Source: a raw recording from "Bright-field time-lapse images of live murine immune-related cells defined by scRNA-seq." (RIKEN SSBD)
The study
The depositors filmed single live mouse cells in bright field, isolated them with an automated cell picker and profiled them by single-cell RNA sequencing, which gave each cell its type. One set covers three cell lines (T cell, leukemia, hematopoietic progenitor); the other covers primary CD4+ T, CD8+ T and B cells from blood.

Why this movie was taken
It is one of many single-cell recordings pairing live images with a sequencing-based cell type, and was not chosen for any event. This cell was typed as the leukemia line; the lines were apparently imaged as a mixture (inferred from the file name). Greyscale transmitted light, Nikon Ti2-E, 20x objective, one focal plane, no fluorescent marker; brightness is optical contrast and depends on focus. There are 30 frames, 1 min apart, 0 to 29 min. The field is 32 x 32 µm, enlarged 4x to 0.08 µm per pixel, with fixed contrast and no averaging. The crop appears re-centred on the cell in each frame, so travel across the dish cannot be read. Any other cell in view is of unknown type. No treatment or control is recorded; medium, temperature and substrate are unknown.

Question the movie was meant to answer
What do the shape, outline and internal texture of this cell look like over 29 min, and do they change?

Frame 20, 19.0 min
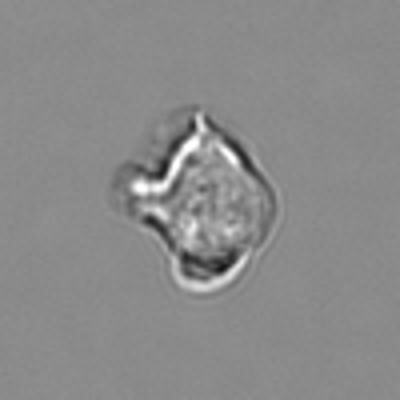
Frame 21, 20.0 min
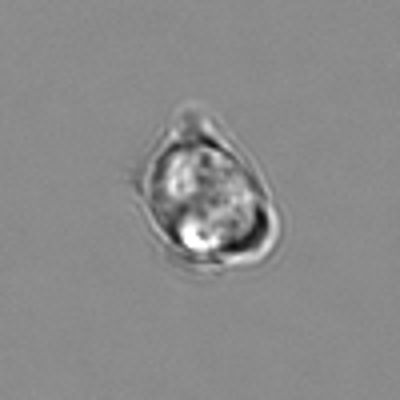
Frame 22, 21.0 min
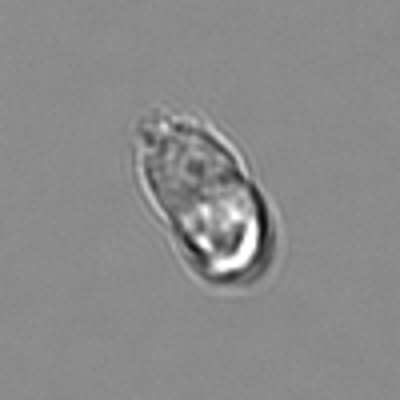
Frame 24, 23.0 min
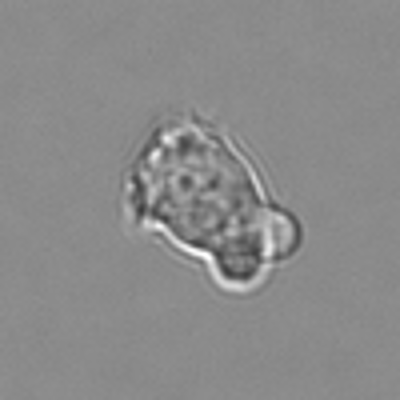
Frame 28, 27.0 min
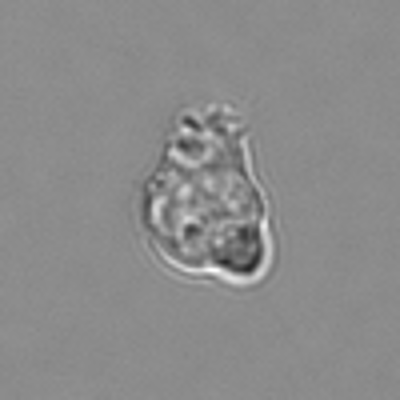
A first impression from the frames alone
Stalk gives way to a clear hemisphere beside a granular knob, then disappears. In the frames, a strongly refractile bent stalk occupies one corner of the rear at 22 min. At 23 min a smooth, granule-free hemisphere with a sharp line at its base sits near that site, next to a granular knob with opposite edge contrast. By 24 min only the shrinking knob remains. The notes discuss the hemisphere as a bleb but not its possible origin in the stalk. By inference, a thin tail or tether may have been inflated by cytoplasm, or the stalk and hemisphere are one bulge seen at two tilts. Two structurally different bulges side by side would suggest the rear cortex is patchy, with one region excluding organelles and its neighbour admitting them. Blebs are known to begin without visible cortex or organelles, but a shed vesicle passing out of focus is also possible.

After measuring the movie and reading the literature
A leukemia cell briefly shows a clear bulge
In one of 30 frames, one mouse leukemia cell shows a clear round bulge about 4 micrometres wide that is gone a minute later; it looks like an ordinary membrane bleb, and whether it grew from the bright stalk seen a minute earlier cannot be tested at one frame per minute.

What could not be tested comes first. At one frame a minute, in one plane and without markers, neither the growth nor the loss of the bulge is seen, and the test that would tie it to the stalk failed: registering the cell between the two frames does no better than an unrelated frame. This is one event in one cell.

The event itself is there. A polarised, constantly reshaping leukemia cell shows a bright bent stalk at one end at 22 min. At 23 min a smooth, dark-rimmed bulge stands at that end beside a darker knob; at 24 min the bulge is gone. Its outer rim is circular, radius 1.96 um, to within 0.38 px. Noise, repeated frames and saturation do not explain it. Which end is the rear is inferred, since the crop follows the cell.

Three parts of the first description weaken. The sharp base line continues the cell's own bright edge, and a halo lies in nearly the same place a minute later, so it need not be a partition. I first took the bulge for a whole sphere overlapping the body, but no inner rim rises above the null, so hemisphere and sphere both stand. Second, the knob is not specially granular: with fringes removed its texture is 5.6, against 2.6 in the bulge and 7.0 at the body median, and 27% of body arcs are smoother than the knob. Simpler measures give no clear order or the reverse, and defocus with 4x enlargement could smooth the lumen. Opposite edge contrast needs no different structure: in frame 26 one outline switches contrast along its length. Third, a dark knob is present again at 26-28 min.

The full sequence appears in 0 of 5 other movies; clear bulges appear by eye in 2 of 5, both leukemia. Only 2 of 4 stalks are followed by a bulge nearby. A search for a detached vesicle in frames 22-27 found none of that size, while a pasted copy was found; one that left the crop is not excluded.

The simplest account is an ordinary bleb, about 70%. Reviews describe growth in tens of seconds by actin-free cytoplasm, then cortex assembly and retraction; a model assumes about a minute per cycle. Neighbouring blebs in different phases differ in cytoplasmic fluidity, so a patchy cortex is not required. Even a stalk-to-bleb step would have a relative in print, since filopodia-bearing sites bleb more (PMC9337749).

The record analyses no such event, and no linked paper was found.

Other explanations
How stalk and bulge are linked (each compatible with a bleb): (a) one protrusion at two tilts, about 25%. For: the stalk looks blurred and tilted. Against: its base sits nearer the knob in crop coordinates, though rotation is unresolved. (b) A thin tail inflated by cytoplasm, about 10%. For: successive frames; filopodia- and microspike-bearing sites are reported to bleb more (PMC9337749). Against: no intermediate; frame 20's stalk is not followed by a clear bulge, and only 2 of 4 stalks are followed by any bulge. (c) Unrelated, or undecidable: the rest.
What the bulge is, if not a bleb: (d) shed or passing vesicle, about 15%. Test: detached-object search in frames 22-27. No object of bulge size; the only patches are 42-136 px, within 4-9 px of the cell, those in frames 23-25 at the upper-left or top end, while a pasted copy of the bulge was found at 1446 px. A vesicle that left the crop or went far out of focus is not excluded, and the undetected inner rim gives no support to a free sphere.
(e) Patchy rear cortex sorting organelles, about 5%. Against: knob texture is ordinary for the body (27th percentile) and height can explain the contrast.
(f) Early apoptosis, about 3%: area stays 115-167 um2 and reshaping continues to 29 min.
(g) Imaging or display artefact for the bulge's presence, under 2%.
Could processing have made it? No averaging or dropped frames. 4x bicubic enlargement of 0.32 um pixels and defocus can smooth the lumen and make fringes, so 'granule-free' may be partly optical; recentring hides travel and a vesicle's escape; single-plane projection could create the base line.

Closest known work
Nearest opened: PMC9337749, bleb review. Same: fast round protrusion filled by actin-free cytoplasm; sites with filopodia or microspikes bleb more. Differs: Dictyostelium and zebrafish germ cells, mostly the leading edge. Left as new: at most that a clear bulge followed a stalk at one end of one mouse leukemia cell, with the link untested.
PMC3989058 (opened): growing bleb lacks F-actin, then cortex forms and can retract it.
PMC7817837 (opened): cytoplasm of expanding blebs is more fluid than that of retracting blebs in DLD1 cells; neighbours may differ by phase. Differs: human carcinoma, fluorescence.
PMC7028084 (opened): Arp3-depleted T cells with transient balloon-like protrusions at the front. Differs: perturbed cells.
PMC4632591 (opened): about 1 min bleb cycle as a modelling assumption.
PMC11068741 and PMC4749172 (abstracts only): blebbing THP-1 monocytes; spontaneously blebbing Walker cells. Lorentzen 2011, rigid uropod-like structure in blebbing cells: reference title only.

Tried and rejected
Whole-sphere reading of the bulge: inner rim not detected above null, so withdrawn as a claim. Registration of frame 23 to 24: fails its null. Plain and band-pass texture: confounded by fringes and line, and they disagree with the arc residual. Dark-pixel area as knob size: picks up body edges. Searches for tethers inflating into blebs, granule-excluding blebs, and bright-field polarity with focus: no direct match.

